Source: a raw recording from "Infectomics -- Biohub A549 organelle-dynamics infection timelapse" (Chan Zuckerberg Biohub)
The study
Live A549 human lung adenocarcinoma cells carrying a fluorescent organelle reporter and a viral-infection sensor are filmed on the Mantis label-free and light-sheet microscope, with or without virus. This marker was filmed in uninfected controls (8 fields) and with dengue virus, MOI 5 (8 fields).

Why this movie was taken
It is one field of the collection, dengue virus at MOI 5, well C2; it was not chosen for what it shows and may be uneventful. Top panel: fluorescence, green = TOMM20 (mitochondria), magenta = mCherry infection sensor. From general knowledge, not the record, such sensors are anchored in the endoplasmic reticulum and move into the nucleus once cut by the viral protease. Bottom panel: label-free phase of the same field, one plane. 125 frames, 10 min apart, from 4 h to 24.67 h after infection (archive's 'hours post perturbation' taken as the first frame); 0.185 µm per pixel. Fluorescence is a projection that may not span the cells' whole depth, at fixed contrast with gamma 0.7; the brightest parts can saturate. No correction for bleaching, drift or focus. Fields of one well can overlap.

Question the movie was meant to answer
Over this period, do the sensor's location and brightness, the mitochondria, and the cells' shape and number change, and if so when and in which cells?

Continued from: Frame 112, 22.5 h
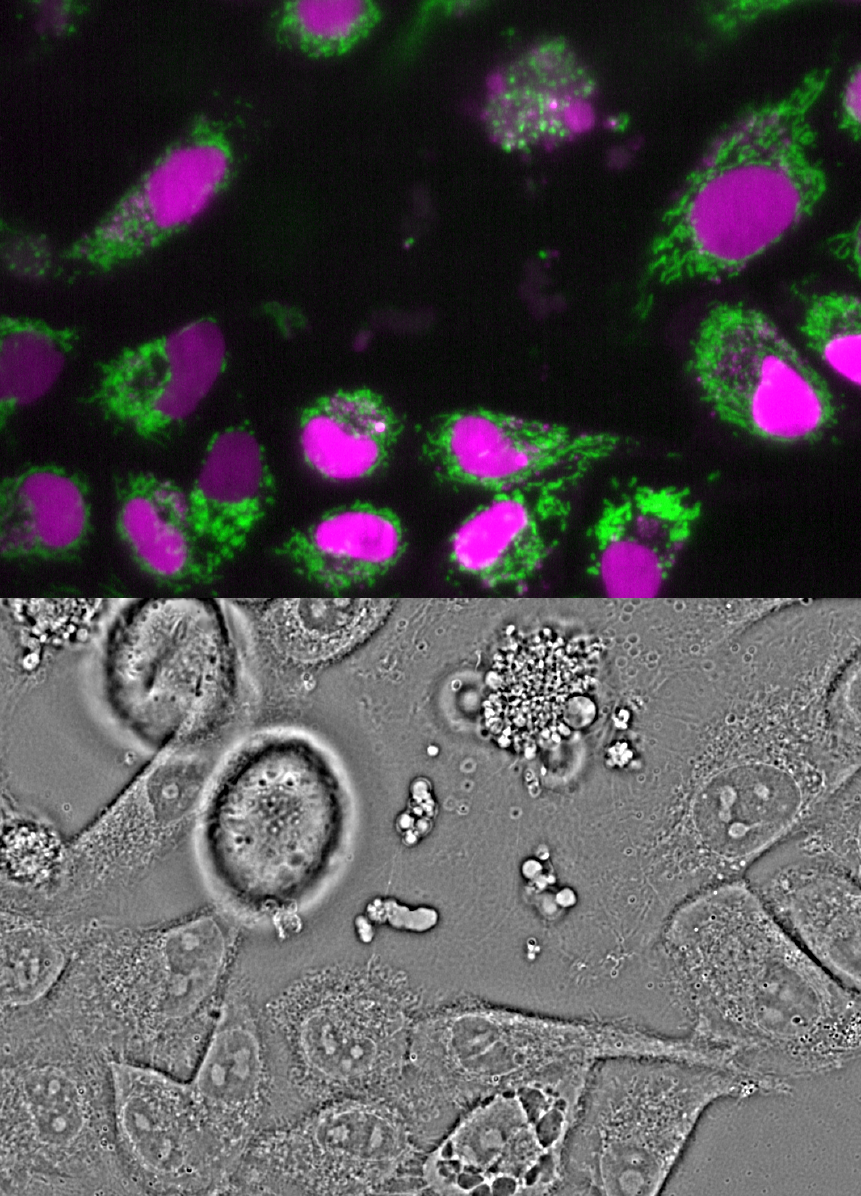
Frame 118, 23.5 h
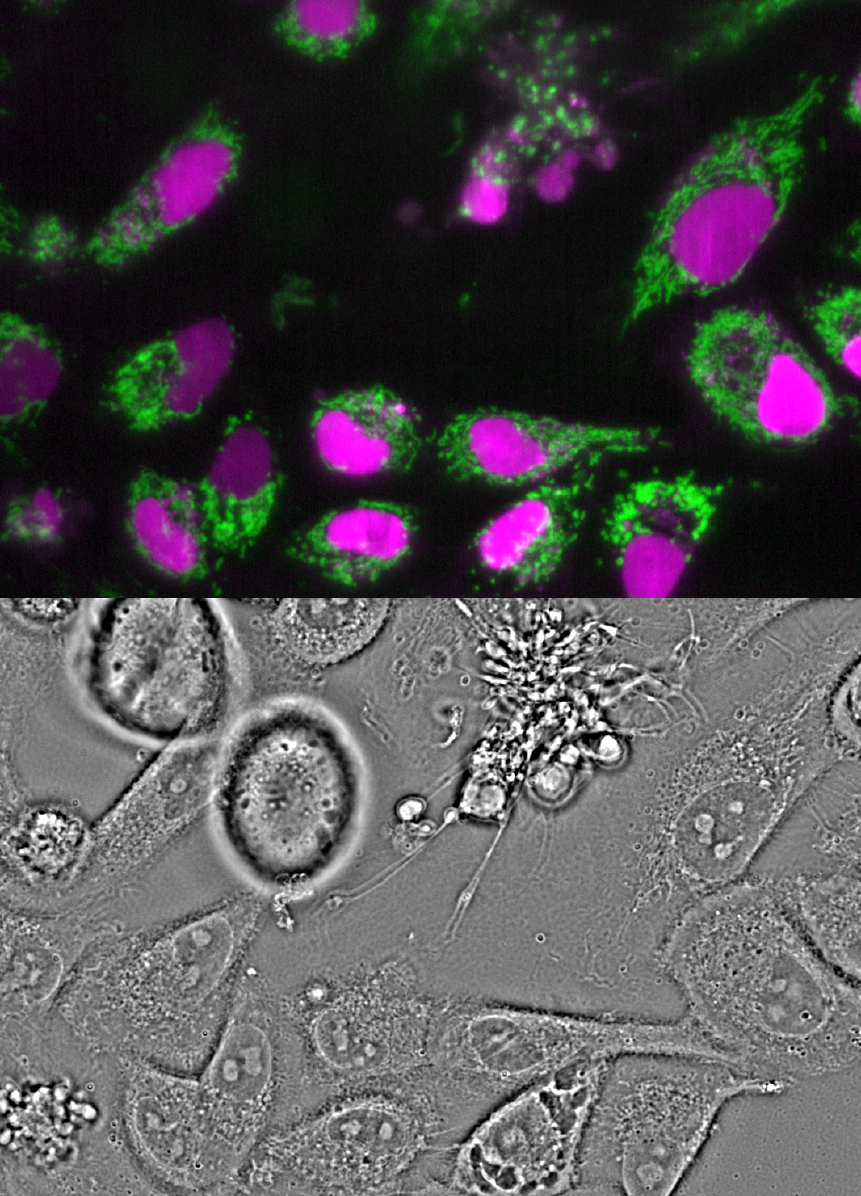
A second cell collapses: the bottom-left cell is spread with a sensor-filled nucleus and ordinary mitochondria until 23.2 h, then contracts into a granular, blebbed mass by 23.3 h. By 23.5 h its TOMM20 is bunched around a small, irregular mCherry remnant. This resembles the large cell's apoptosis-like collapse, again with no mitochondrial fragmentation or sensor jump just beforehand, although its sensor had long been nuclear. Late collapses also occur in other dengue fields of this well, while none was seen in three uninfected fields, so infection probably raises the risk of death; the movie does not show by what route.

The large cell's compact mass loosens after 22.7 h and by 23.3 h extends long, beaded strands, probably late apoptotic membrane protrusions or drawn-out attachments. Bright mCherry-filled spheres reappear along its lower edge from 23.2 h, which supports movement or focus as the reason they dimmed. Most detached bleb clusters have drifted off.

The vacuolated cell remains intact, the lower-edge cell's TOMM20 patches rejoin into an arch, and other nuclei keep their sensor levels.

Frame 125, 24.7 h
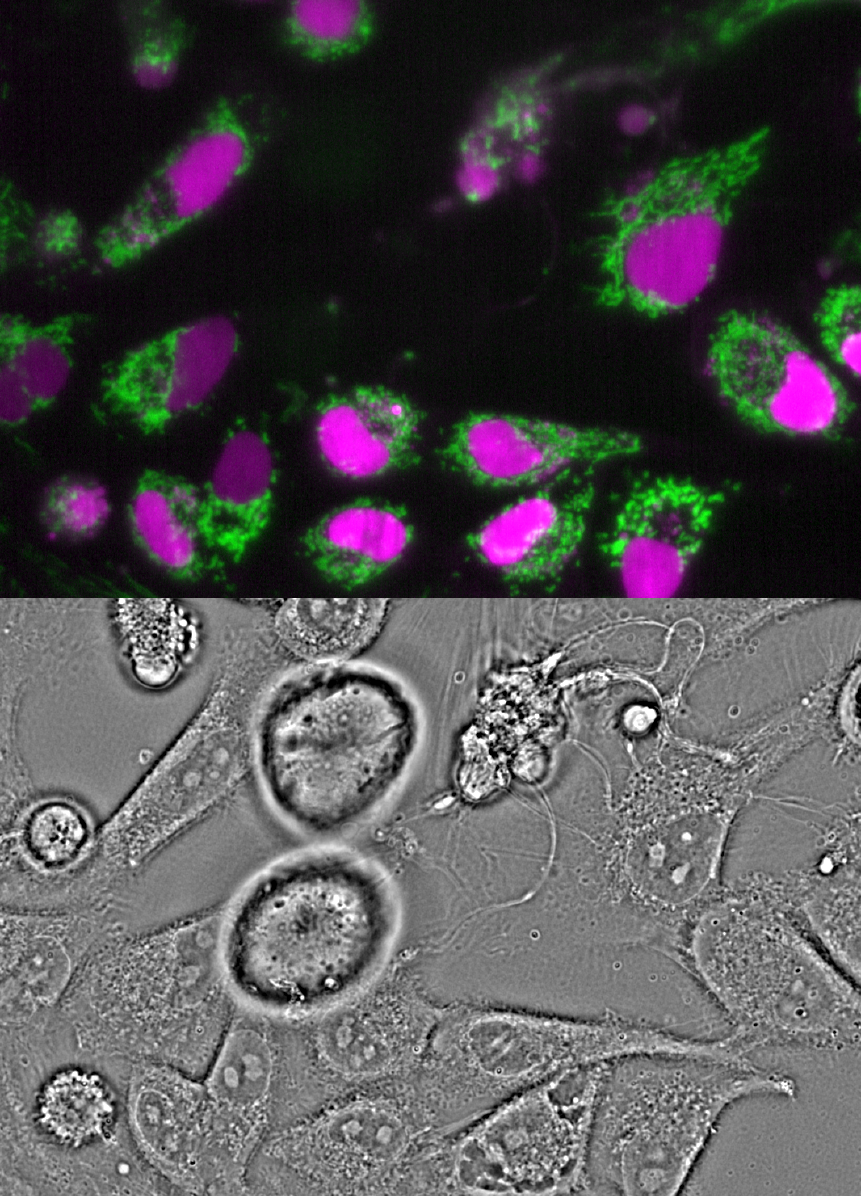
The recording ends with the dead cells compacting and the survivors still remodelling. The large multinucleate cell's beaded strands draw together into a dense mass by 24.3 to 24.7 h, leaving long loops of membrane. Its TOMM20 dots blur and its mCherry spheres dim, probably through protein loss, though focus may contribute. The bottom-left cell's blebs tighten into a granular ball, while the small granular cell at the left edge becomes a smoother sphere, perhaps swelling as its membrane fails. Another blebbed, probably dying cell moves in from the upper edge.

The elongated upper-right cell withdraws its lower process by 24.0 h, then fans mitochondrial threads leftward and upward, consistent with repolarisation. The vacuolated cell's vacuoles become fewer and paler without disappearing, and its mitochondria remain short, so recovery is at most partial. The lower-edge cell's TOMM20 arch opens into a looser ring. Both old rounded cells end side by side, undivided.

Every surviving spread cell ends with its sensor several times more concentrated in the nucleus than in the cytoplasm, the dim family included. Uninfected cells never reach that state, so dengue protease release is the likeliest cause, although no viral protein is imaged.

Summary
Dengue-exposed A549 cells move their sensor from cytoplasm to nucleus early, keep dividing and rearranging their mitochondria, and some die late. At 4.0 h most nuclei are no brighter than their cytoplasm. Nuclear mCherry rises from about 5 h while the cytoplasm dims; by 9.8 h bright nuclei exceed their cytoplasm about tenfold. Total mCherry barely changes through 9 h, so this is mainly relocation. At mitosis the sensor spreads through the cell, then returns to the daughters' nuclei within 10 to 30 minutes, fitting a soluble pool. Six cells visibly divide (9.2, 11.5, about 14.7 and, in one cluster, 15.5 to 16.0 h). Their mitochondria shorten for division, then regrow; other networks extend and retract, largely threadlike.

The multinucleate cell collapses between 21.5 and 21.7 h and breaks into blebs, an apoptosis-like death. A bottom-left cell, probably a daughter from the 15.8 h division, follows at 23.3 h. One lower cell fills with vacuoles from 20.3 h. Two rounded cells present at 4.0 h never visibly divide or respread.

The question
Location and brightness change clearly. Nuclear mCherry starts rising at about 5 to 6 h in the upper-right and several bottom cells, nears its plateau by 9 to 10 h, and lags in the upper-left and crescent-mitochondria cells. By 17 h even the dim crescent daughters hold five to six times more sensor in the nucleus than around it. Three uninfected fields keep nuclei darker than their cytoplasm throughout, with no such rise, and two other dengue fields show the same rise. A similar reporter in U2OS cells moved from about 8 h after dengue infection and not in mock cells (PMC9640912). Protease cleavage is therefore the likeliest cause; leak, focus or reporter build-up explain it poorly. The comparison rests on one infected and one control well, and no viral protein is imaged.

Mitochondria change transiently at division and after collapse; one lower-edge cell holds a lasting TOMM20 clump, and the vacuolated cell's network fragments. Uninfected networks can also become short late, so fragmentation alone is no dengue sign. Number rises through the 16.0 h divisions; shape changes most at mitosis and at the two collapses. Cells crossing the edges prevent an exact count. Late collapses recur in other dengue fields and were not seen in uninfected ones, so infection probably contributes.

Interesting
1. Sensor brightness differs between families, but relocation does not. The crescent daughters stay dim to 24.7 h, yet their sensor is as clearly nuclear as their neighbours'. The upper-left daughters are brighter at 16.0 h than their parent at 9.8 h, suggesting later or continuing release. Brightness may follow reporter expression. Confidence is high in the pattern, moderate in protease as cause. Dengue NS3 staining and a cleavage-resistant sensor would test it.

2. Both watched deaths begin within one ten-minute step, hours after the sensor became nuclear, without prior network fragmentation. Commitment may be hidden, or collapse may precede mitochondrial break-up. Confidence is high in the order, moderate in a viral contribution. Caspase and membrane-integrity reporters, faster imaging and death counts over more wells would help.

3. One lower cell's vacuoles enlarge to several micrometres by 22.3 h, then become fewer but persist, while its nucleus keeps mCherry and its mitochondria fragment. Similar vacuolated cells appear in other dengue fields and were not seen in the uninfected ones, so this may be infection-linked swelling of ER, endosomes or macropinosomes. Confidence is moderate in the association, low in identity. Dextran uptake with Rab5, LAMP1 and ER markers would distinguish them.

